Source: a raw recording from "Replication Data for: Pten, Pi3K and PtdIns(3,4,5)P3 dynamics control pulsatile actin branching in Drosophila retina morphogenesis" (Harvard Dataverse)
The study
The authors film living Drosophila retinas (pupal, inferred; exact age not recorded) by confocal microscopy, comparing wild type with eyes altered in Pten, Pi3K or Rac, using reporters of junctions, F-actin, myosin II, Abi, PIP3, Rac1, Pi3K and Pten. Pi3K makes the lipid PIP3; Pten removes it.

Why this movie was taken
It is one of three listed wild-type recordings with this reporter pair, made to follow Pten and F-actin together. Green is GFP::Pten2 and magenta is Lifeact::Ruby (F-actin), both GMR-driven; overlap is white. The view is face-on: each ommatidium has four cone cells inside two primary pigment cells, surrounded by lattice cells and bristles. There are 66 frames about 60 s apart, 0 to 65.3 min, at a stated 0.133 µm per pixel. No stimulus is recorded. Stacks were z-aligned, smoothed and projected; this version is the maximum of two projections, apparently from different depths, so depth is lost. Contrast is fixed, but brightness cannot be compared between movies. The eye is curved and the slab thin: dark edges, changes in visible area and fading may reflect focus drift or bleaching, and whole-field jumps are probably stage, focus or animal movement.

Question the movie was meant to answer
Where are the Pten and F-actin signals in the retinal cells, do they change over about an hour, and are any changes related to each other or to cell shape?

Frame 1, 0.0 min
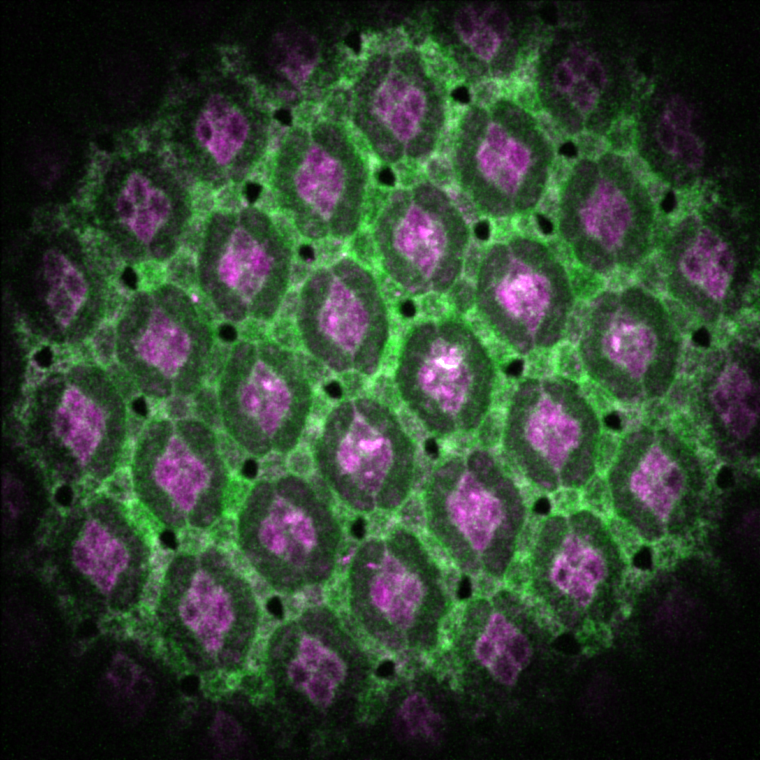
The fly eye packs each lens unit into an epithelium that must set its cell shapes precisely: four cone cells sit inside two primary pigment cells, and a shared lattice of narrow secondary and tertiary pigment cells, with bristle groups at alternate corners, joins neighbouring units. Work in this and other epithelia shows that actomyosin pulls junctions shorter, whereas branched actin, promoted by Rac and often by PIP3, pushes them outward. Pi3K makes PIP3 and Pten removes it, so where Pten accumulates could help decide when a lattice contact contracts or expands. The movie asks whether Pten and F-actin levels vary together, or with cell shape, over an hour.

At the start, the pattern is already well ordered: paired primaries enclose each cone group, and mostly single lattice cells separate units, so most surplus cells have probably been removed. GFP::Pten2 is strongest in the lattice, as diffuse signal plus brighter cell outlines, with neighbouring cells differing in level. Primaries are dim in both reporters. Lifeact is strongest in the cone cells, with intense patches in a few central units. Bristle sites exclude both signals, probably because GMR drives little expression there. Because driver strength and merged depths also shape these contrasts, changes within one cell will be more informative than differences between cell types.

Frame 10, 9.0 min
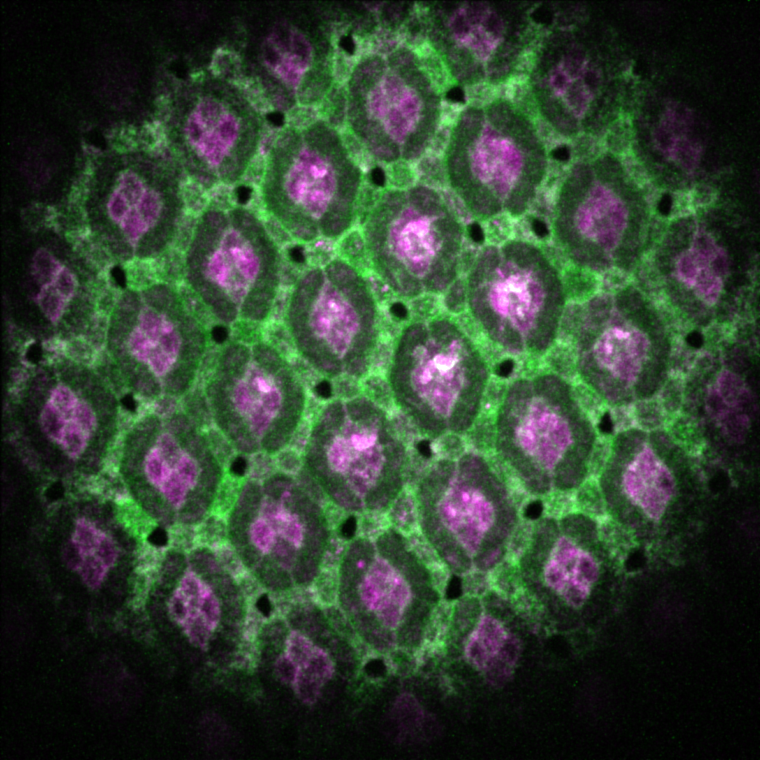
Over these nine minutes the cone cell groups remodel F-actin one unit at a time while the lattice keeps its neighbours. In the unit with the strongest patch, a bright ribbon at one pole of the cone group thickens, while a second Lifeact clump beside it stays separate. Near the edge of the field, another unit's patch brightens between 5 and 7 min, and a bright central unit intensifies by about 5 min. Neighbouring units do not change together, so local actin assembly or rearrangement is plausible. However, the brightest units cluster near the middle of the curved eye, where the slab probably lies deeper, so some brightening could be a focus change.

GFP::Pten2 rises in the same cone patches as Lifeact: by about half in the outer unit between 3 and 7 min, and by about a quarter in the central one. Either Pten joins the actin-rich membrane, or that membrane folds and raises both reporters.

Lattice Pten is steadier: strongly labelled bristle-side cells remain strong next to weaker neighbours, which fits lasting differences in expression or protein level. I see no cell loss, but lattice contacts are not frozen; they typically change length by about 0.5 µm.

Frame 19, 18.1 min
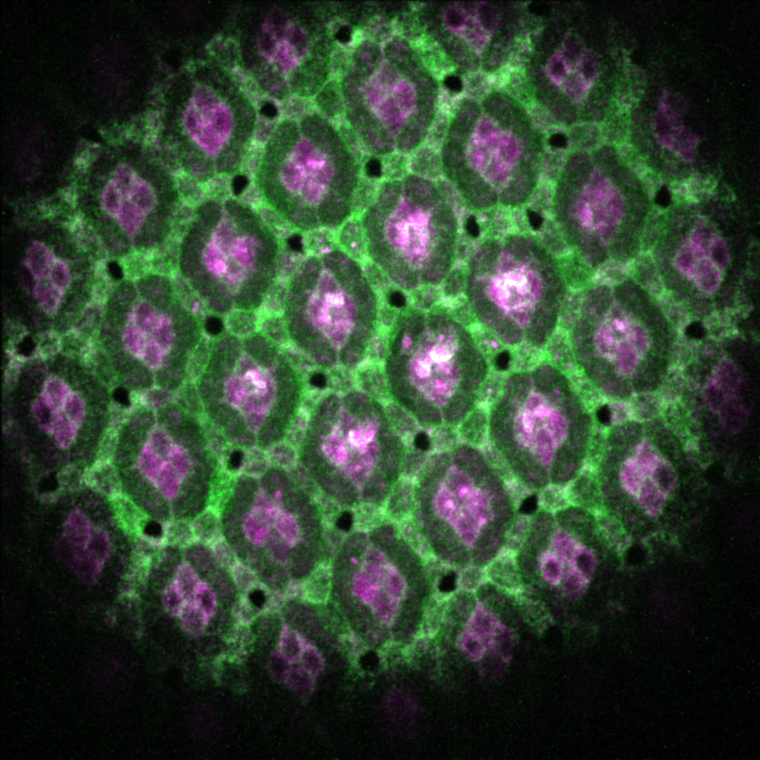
Cone groups keep rearranging F-actin on a scale of minutes, each on its own schedule. A central unit gains a compact bright patch by about 11 min and keeps it to 18 min, while a nearby unit's patch strengthens around 16 to 18 min. GFP::Pten2 rises with Lifeact at both sites, so these patches carry both reporters. In the strongest unit, the two clumps join briefly at 11 to 12 min and part again by 15. Short actin-rich flaps reach over the primary pigment cell at 10 to 12 min, which suits membrane ruffling. A separate body also appears at the edge of this cone group at about 9 to 10 min, first pale with some Pten, then strongly Lifeact-dominant by 13 to 15 min, and persists.

Lattice cells also carry small, mobile Lifeact spots, some newly visible around 13 to 16 min, without matching Pten spots. They may be actin-coated vesicles, or reporter held in acidic compartments, where GFP dims more readily than Ruby.

Lattice Pten shows mostly lasting cell differences; one bristle-side cell dips after 12 min but keeps visible label. Near the strongest unit, the GFP::Pten2 accumulation where three lattice cells meet becomes brighter and more compact from about 16 min, hinting that Pten-rich membrane gathers at this junction.

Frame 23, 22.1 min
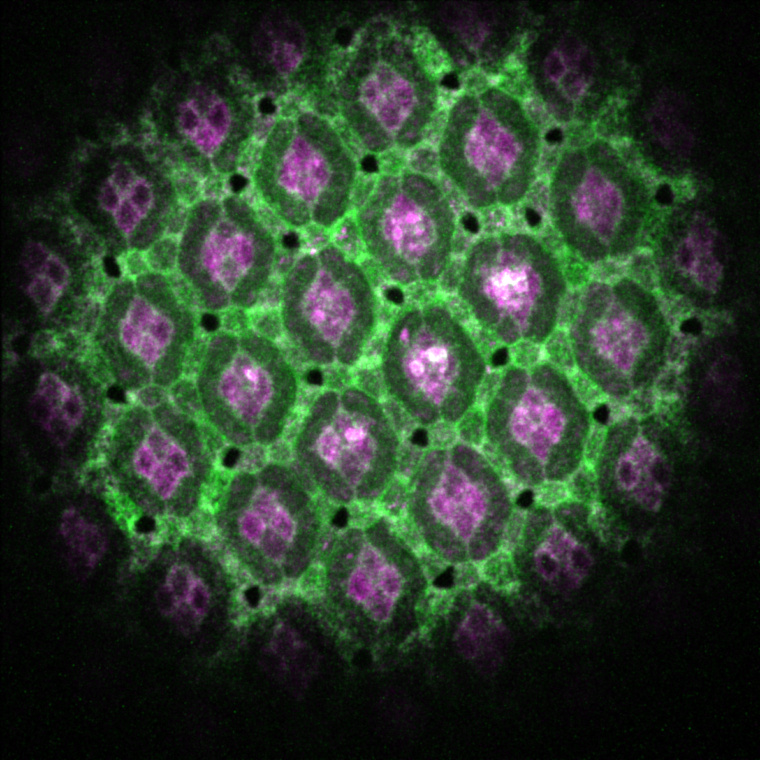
The most informative change here is a shift in sampled depth. Between 21 and 22 min, Lifeact patches fade together in several central cone groups while units around the rim dim; the visible tissue area falls by about a sixth in one step. Earlier fluctuations were unit by unit, so one simultaneous step argues against synchronized actin disassembly. If the slab moved outward on the domed eye, it would lose the rim and cut central cone cells nearer their apical junctions; the patches would then probably lie deeper, and some could belong to photoreceptor tips below the cone cells, which GMR also drives. GFP::Pten2 at the brightest patches falls in the same step, in some units by a fifth to a third, so the patches carry both reporters.

Some remodelling precedes this step. In the strongest unit, F-actin resolves into a rounded, ring-like structure beside the main mass by 20 min, and it persists at 22 min, as does the separate body at the cone group's edge. The ring could be actin around a large vesicle or a protrusion in cross-section.

Strong GFP::Pten2 cells mostly stay strong. At the lattice corner beside the strongest unit, the Pten accumulation is a compact bright node from 20 min, before the depth step, so focus alone does not explain it. Mobile Lifeact spots remain between central units without matching Pten.

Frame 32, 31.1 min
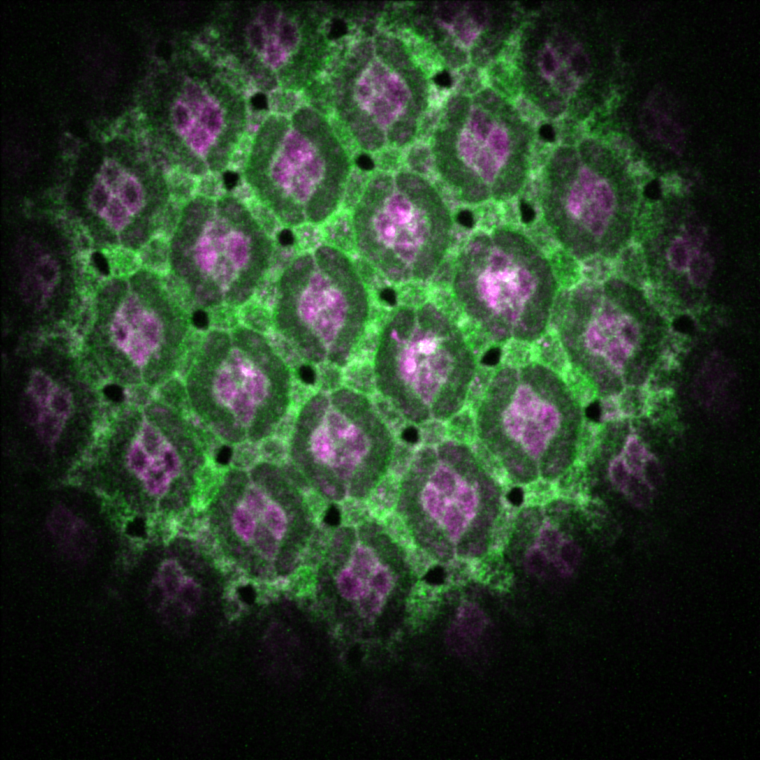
A lattice junction contracts here while its Pten stays concentrated. At the corner beside the strongest unit, the lattice neck narrows from about 4.2 µm to 3.1–3.4 µm by 26 to 28 min, and GFP::Pten2 fills a bright compact node, while Lifeact there stays low. Narrowing then reverses from about 30 min. In other tissue such as the notum, junctions shrink to four-way vertices and reopen, driven by fluctuating tension (PMC5703647); in the pupal eye, lattice contacts are known to contract and grow (PMC12848579). Membrane crowding could brighten the node as well as Pten recruitment.

Cone groups keep redistributing F-actin without visibly reshaping their unit. In the strongest unit, the ring-like structure fills in to a compact body by about 26 min and still sits beside the main Lifeact mass at 31. The separate body at the cone group's edge stretches into a curved streak at 28 and keeps a thin tail toward the cone group at 30 to 31 min, so a tethered process or tubule now fits better than a free vesicle. A neighbouring unit loses its bright patch within about four minutes, and Pten there falls too.

Some of this is still depth: one rim becomes clearer as the opposite rim fades, suggesting slight tilt. Lifeact spots in the lattice come and go without matching Pten spots.

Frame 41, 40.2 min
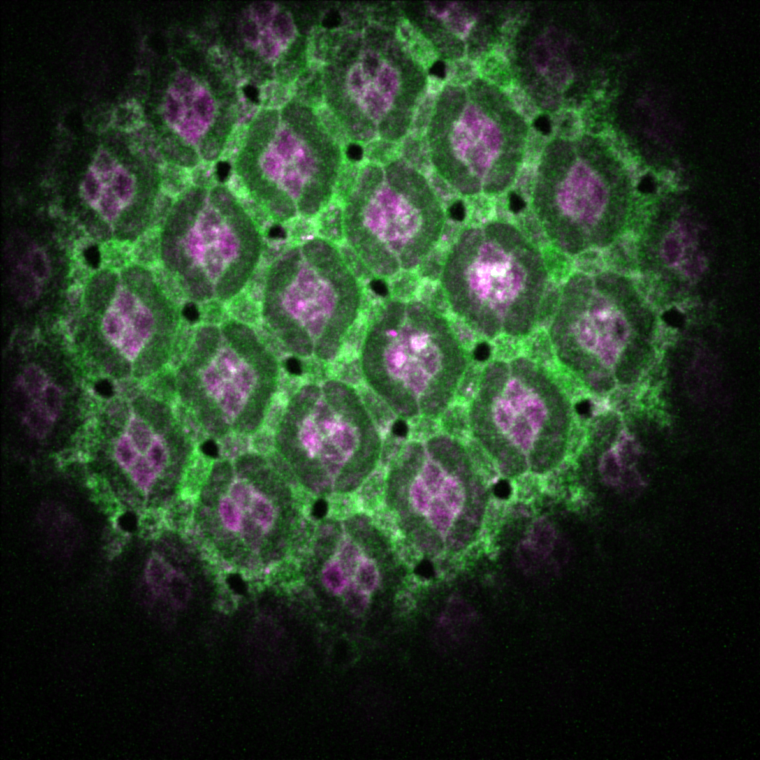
The contracted lattice junction now expands, and F-actin rises with it. At the corner beside the strongest unit, the compact node opens into an elongated contact between the two flanking lattice cells; the lattice neck there widens from about 3.5 µm at 30 min to about 5 µm at 36 to 38 min. Lifeact along it increases by about a fifth between 30 and 34 min, before the width peaks, which suits branched actin pushing a contact outward. GFP::Pten2 stays bright throughout, so Pten does not simply leave as the contact grows. The cells may have swapped neighbours through a four-way vertex, but merged depths prevent me from proving it.

Cone groups keep rearranging F-actin inside steady unit outlines. The strongest unit keeps its main mass and the compact body beside it, although the mass dims briefly near 38 min. The body at the cone group's edge changes fastest: a streak at 34 min, compact at 36, elongated again at 37, barely detectable at 38, then flat against the cone border at 40. This suits a flexible tubule or process moving through the slab; its position over the primary pigment cell means it may belong to that cell.

Lattice Lifeact spots between central units are bright around 34 to 38 min, then weaken, and neither they nor the edge body carry clear matching Pten.

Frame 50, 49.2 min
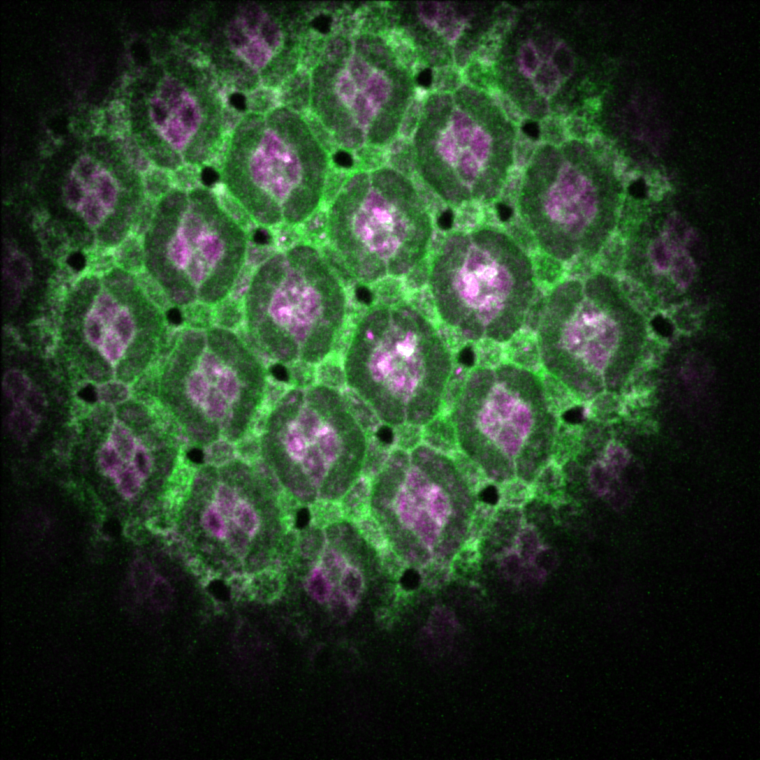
The most informative event is in the strongest unit, where the Lifeact body at the cone group's edge moves away from it. It lies against the cone border at 40 min, tilts outward as a short streak by 43, then rounds up and sits clear of the border from 44 to 49 min, over the primary pigment cell. This favours a motile vesicle, or a process whose thin tail has left the slab, over a fixed cone protrusion.

Cone groups still redistribute F-actin unit by unit. The main mass in that unit is whitest around 44 to 46 min, as both reporters brighten together; stacked membrane or shifting depth explains this as well as Pten recruitment does. Another unit brightens near 46 min and fades by 48, and its Pten rises and falls with it.

A lattice Lifeact spot appears at 46 min and is gone by 48, without a matching Pten spot. The lattice contact beside the strongest unit relaxes from about 5 µm to about 4.4 µm by 44 min and then stays near that length, with Pten still bright along it. The strongly Pten-labelled bristle-side cell stays strong, again suggesting lasting differences in level.

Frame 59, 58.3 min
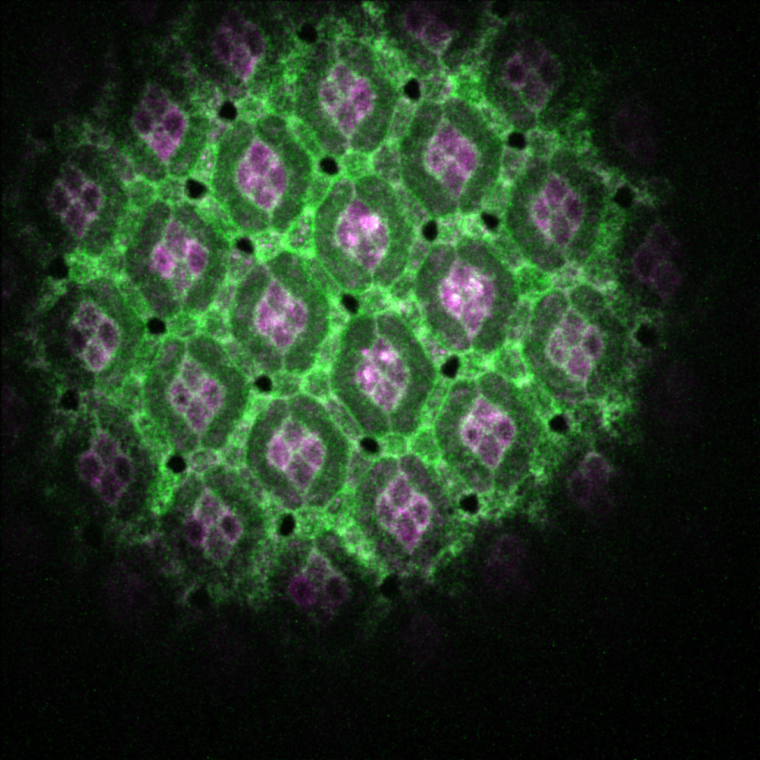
Cone cells lose much of their concentrated F-actin signal over this interval, but not all at once. In the strongest unit, the white mass shrinks between 50 and 53 min and leaves smaller patches, with Pten falling in the same places, whereas the neighbouring bright unit holds its mass until about 55 min and then weakens. This staggered timing fits local remodelling. By 58 min, however, cone outlines are crisper in many units as part of the rim dims, so a shift toward the cone junctions probably contributes.

The Lifeact body over the primary pigment cell fades near 52 min, is bright beside the cone border at 54 to 56, and is faint there at 58. If it is one body, it has moved back to the border it left: it may be a vesicle travelling back and forth or a process tethered outside the slab.

I see no clear cell loss, though lattice contacts still fluctuate by about half a micrometre. A strongly Pten-labelled bristle-side cell near the rim stays bright through 56 min and weakens by 58 as its surroundings dim, so this is weak evidence for Pten loss.

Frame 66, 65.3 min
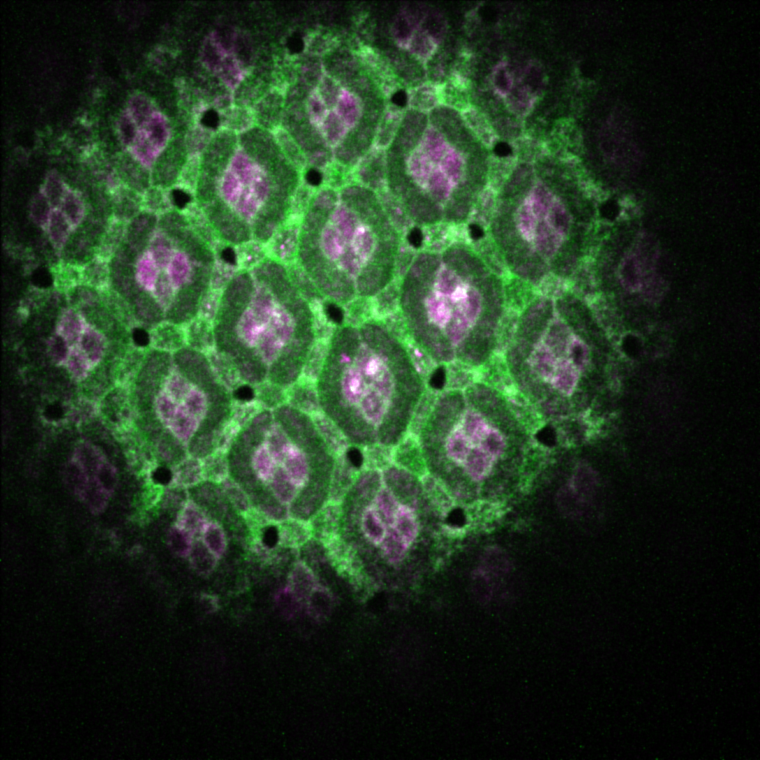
Some cone groups concentrate F-actin again while another loses it. In the unit with the mobile edge body, two compact Lifeact patches sharpen from about 60 to 62 min and persist, and Pten rises in them. Its bright neighbour also regains a small dense patch by 63 to 65 min, whereas the next central unit's patch fades from about 59 min. Mean Lifeact across the brightening groups hardly changes, so this looks more like redistribution than net assembly. Opposite changes are hard to explain by one uniform focus shift, though local tilt could contribute.

The edge body stays beside the cone border: it is compact at 60 to 62 min, then spreads into a short forked shape by 64 to 65, again suggesting a flexible tethered process. Lattice Lifeact spots show beside a bristle from about 58 to 60 min and again at 64 to 65, mostly without Pten counterparts.

Lattice cells keep similar differences in Pten level to the end. At the corner beside the strongest unit, the Pten-rich junction changes from a compact node to a slanting band at 61 to 64 min, so it is still remodelling. The pattern is stable as a whole, but its contacts keep fluctuating and its actin keeps moving.

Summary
The pupal eye maintains a hexagonal cell lattice while its cells turn over actin and its contacts fluctuate. In other work on this tissue, lattice contacts contract and grow through pulsed actomyosin (PMC12848579); Pten could influence this by removing PIP3. From 0 to 65.3 min, cone groups stay enclosed by paired primary pigment cells, and no lattice cell is clearly lost. GFP::Pten2 remains strongest in lattice cells, with uneven levels between them. Lifeact remains strongest in cone groups, where patches strengthen and weaken unit by unit: one forms at about 11 min, the strongest shrinks at 50 to 53 min, and others sharpen at 60 to 65 min. Pten rises and falls with Lifeact in these patches. Lattice contacts average about 3.3 µm and each varies by roughly 1.3 µm. At one corner, the lattice neck narrows to 3.1–3.4 µm at 26 to 28 min around a compact Pten-rich node, then widens to about 5 µm by 36 to 38 min as Lifeact rises. The shared fading at 21 to 22 min and gradual sharpening of cone outlines probably reflect changing depth.

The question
The movie answers this partly. Location is clear, subject to GMR-driven expression and merged depths: Pten is diffuse and along outlines in lattice cells, weaker in primaries, and overlaps F-actin in the brightest cone patches (0, 18.1 and 49.2 min). Lattice Pten shows mostly lasting cell differences: a bright bristle-side cell persists through 0, 18.1, 31.1 and 49.2 min. Across the contacts I could follow, Lifeact tends to be higher when a contact is longer (about 70–75% of contacts, against about 44% expected from time-shifted traces; median correlation only 0.2–0.3), and tends to lead length by a minute or two. Pten shows at most a weak opposite tendency (median −0.05 to −0.1). The other two wild-type recordings give the same pattern. F-actin is therefore modestly linked to contact expansion; a Pten pulse tied to contraction is suggested by the one node but not established, because crowded membrane would also brighten it. Cone co-brightening could reflect stacked membrane or depth.

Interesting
The junction that contracts around a Pten-rich node, then reopens (18.1, 31.1 and 40.2 min), may be a reversible neighbour exchange, as reported in the fly notum (PMC5703647). I am confident that its shape changes, but not that neighbours swap. A junction marker imaged in one thin plane with Pten would decide this, and a membrane marker would separate recruitment from crowding.

The mobile Lifeact body over a primary pigment cell (18.1, 31.1, 49.2 and 65.3 min) shows a thin tail toward the cone group at 28 to 31 min, favouring a tethered process over a free vesicle or acidic compartment. I am confident that it moves, but not what it is. The cone patches are also uncertain: photoreceptor tips beneath cone cells could contribute. Full-depth imaging with one cell type labelled at a time would distinguish these.

One bristle appears to occupy the wrong lattice corner: two bristles flank a short stretch of lattice in every frame shown, while a neighbouring expected site lacks one. This may be tolerated patterning noise. I am fairly confident in the arrangement; lineage imaging from earlier stages could show whether the bristle moved or was specified there.

